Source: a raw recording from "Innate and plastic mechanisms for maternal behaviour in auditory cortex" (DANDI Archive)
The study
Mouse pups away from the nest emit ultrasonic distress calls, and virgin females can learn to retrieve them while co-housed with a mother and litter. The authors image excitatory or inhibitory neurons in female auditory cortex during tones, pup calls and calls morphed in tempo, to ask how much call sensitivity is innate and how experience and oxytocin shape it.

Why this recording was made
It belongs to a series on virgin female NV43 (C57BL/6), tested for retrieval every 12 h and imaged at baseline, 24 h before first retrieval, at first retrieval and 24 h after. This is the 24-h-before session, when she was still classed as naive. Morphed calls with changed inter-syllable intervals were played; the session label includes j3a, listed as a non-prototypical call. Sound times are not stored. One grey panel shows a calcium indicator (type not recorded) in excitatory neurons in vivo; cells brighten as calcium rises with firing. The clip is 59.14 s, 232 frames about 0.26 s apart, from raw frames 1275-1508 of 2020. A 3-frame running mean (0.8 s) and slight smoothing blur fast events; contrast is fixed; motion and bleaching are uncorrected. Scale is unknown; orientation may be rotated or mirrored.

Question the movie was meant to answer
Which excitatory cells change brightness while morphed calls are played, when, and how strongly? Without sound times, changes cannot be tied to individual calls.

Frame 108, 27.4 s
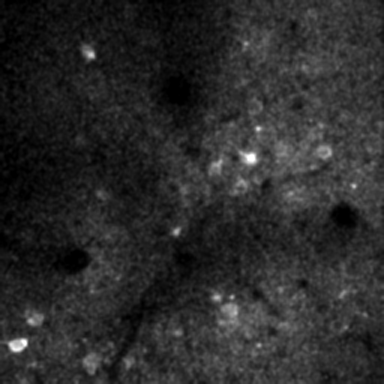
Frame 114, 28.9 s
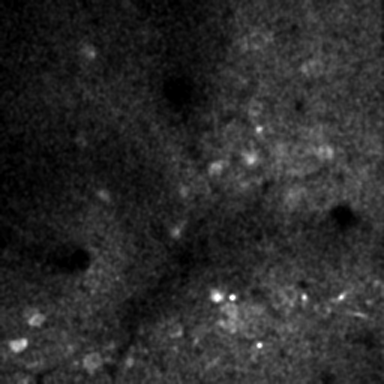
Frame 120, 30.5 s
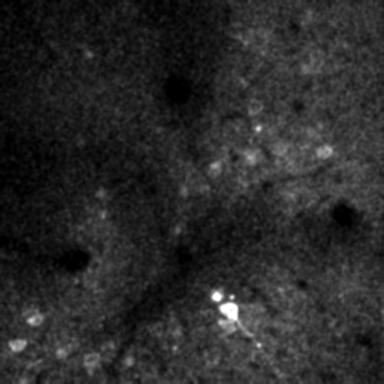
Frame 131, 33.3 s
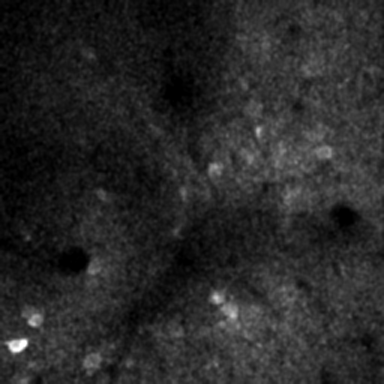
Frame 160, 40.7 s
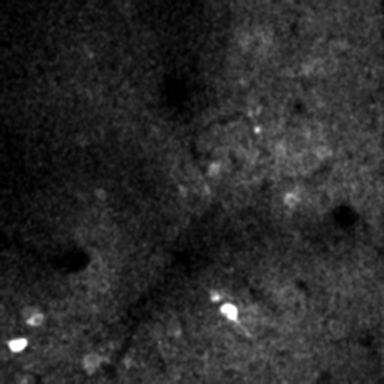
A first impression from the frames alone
A group of processes fires as a unit with no soma of its own in plane, sometimes ahead of the nearby cells. Spots separated by several soma widths brighten together near 28, 36 and, weakly, 57 s, with trace correlations of 0.83-0.92 reported earlier. At 28.7 s they are bright while the compact source and pair are still dim; the compact source rises by 28.9 s and the pair later. At 57 s they again precede the upper cell. Inference: branches of one hidden neuron, or apical dendrites of deeper cells crossing steeply, perhaps with dendritic calcium events. The lead hints at input reaching them first, but two cases cannot establish it.

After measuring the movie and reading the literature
Scattered spots are probably branches of one neuron
Six small bright structures spread over about nine cell widths flashed together in both large events, probably because they are branches of one neuron whose body lies outside the imaged slice, and there is no reliable sign that they fire before the neighbouring cells.

A pyramidal cell's dendrites can cross a thin optical slice many times while its body lies elsewhere. The slice then shows isolated dots and threads that light up together. What is missing should come first: no z-stack, no soma recording and no sound times exist here, so the single parent cell is an inference.

What is seen is clear. Six small structures at lower right brighten together in both large events, near 28 and 36 s (6 of 6, 2 of 2). They rise within about 0.7 frame and correlate at 0.74-0.93, against a 99th percentile of 0.22 for random regions. Three weaker events recruit only 3, 4 and 3 of the six above 3 SD. None of 37 soma-sized bodies in the plane shares the signal, and large transients of the nearby cells barely move the spots.

A later session of the same mouse, rec_15981046, has four structures flashing together in a similar layout. Four real candidate spots drawn at random from that quadrant match as closely with P=0.003. Three of the four lie closer to the centre, as converging branches at another depth would; the fourth does not move measurably, and two of the six structures have no counterpart. The match was made after inspection. Three of 46 soma-sized bodies there also correlate above 0.5 with the group, through the opening seconds. I therefore put the same unit at 75% and one arbor at 85%.

The proposed lead fails. Over five unit events the compact source and upper cell each follow in 2 (P=0.46, 0.43) and the lower cell in 3 (P=0.07). With five events the test is weak, but the order is not consistent. Dendritic spike or back-propagated firing is untested.

Could processing have made this? Drift, focus and scan-line tests are negative. The 3-frame mean and smoothing blur timing and raise correlations, but the random regions and time-shifted traces had the same treatment. Clipping flattens S1 and S4, so durations are not compared. The excerpt is 234 of 2020 raw frames, so event rates and order over the full recording are unknown. The running mean also hides lags shorter than about a frame.

This is ordinary biology. The nearest paper opened, PMC6974354, reports r=0.92 among tuft branches of one layer 5 cell; PMC9233502 reports similar sister branches in auditory cortex; PMC12121936 warns that one neuron can give distant regions. Only this example is new. The record mentions no dendritic analysis; the source paper could not be opened. If treated as separate cells, the six structures would probably count one neuron six times.

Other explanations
1. Several cells' dendrites co-driven by one input or sound: ~10%. For: L1, L2, L3 and cell (177,230) rise at the same time at 28 s (half-rise 107.9-108.8); partial recruitment in small events; 3/46 soma-sized bodies co-active with the second-session group. Against: at 36 s L1/L2 rise ~3.5 frames earlier and L3 and (177,230) give only 24 and 65 units, while all six stay locked; similar layout later.
2. Axon of one cell: ~5%. For: small round spots; axon segments also correlate (PMC12121936). Against: very bright smooth oblique shafts; 3 of 4 matched spots converge.
3. Dendrites of the compact source or the touching pair: ~2%. For: the upper cell's process runs past S4 (frame 120). Against: whole-trace r -0.25 to 0.29 for S1-S4; S4 +23 and +3 in two upper-cell transients of +474 and +483.
4. Plane shift, motion or scan-line artefact: <2%.
5. Spots as input-first leaders: <5%; order varies over five events and is not beyond shifted controls, though five events give low power and the lower cell's P=0.07 is not zero evidence.

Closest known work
Nearest: PMC6974354 (opened, passages). Apical tuft branches of one V1 layer 5 neuron in one field correlate at r=0.92 (25 fields, 14 neurons), with rare branch-specific events. Same: disconnected branches, same correlation. Differs: V1, reconstructed cells, 120 Hz.
PMC9233502 (opened, passages): auditory cortex L2/3 tuft dendrites; traced sister branches typically have similar activity, occasionally single-branch events. Differs: anaesthetised, fear conditioning, soma identified.
PMC12121936 (opened, passages): branches that leave and re-enter the field give far-apart ROIs from one neuron, grouped by correlation. Differs: method paper, tested on CA1 axons.
PMC11677229, PMC7001879 (not opened, abstracts only): tuft-wide calcium events in barrel cortex.
Left as new: only this one example, in this mouse and preparation; no new principle.

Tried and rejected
Lead over nearby cells. Branch-specific decay: S1/S4 seem to outlast S2/S3 at 36 s, but S1/S4 are clipped and ring traces remove the consistent difference (half-falls 143.6, 146.2 vs 145.7, 144.9). L1/L2 as members: own pair (r=0.90), 3.5 frames earlier at 36 s. Scan-row artefact. Groups of two or three in other movies: too many by chance in rec_15980610 (null mean 4.3 groups of at least two), so only groups of four or more counted. The other rec_15981046 groups do not match the layout (mean distance 170 and 40 px). In one, spot (360,137) has a solo event at frame 74; not pursued.

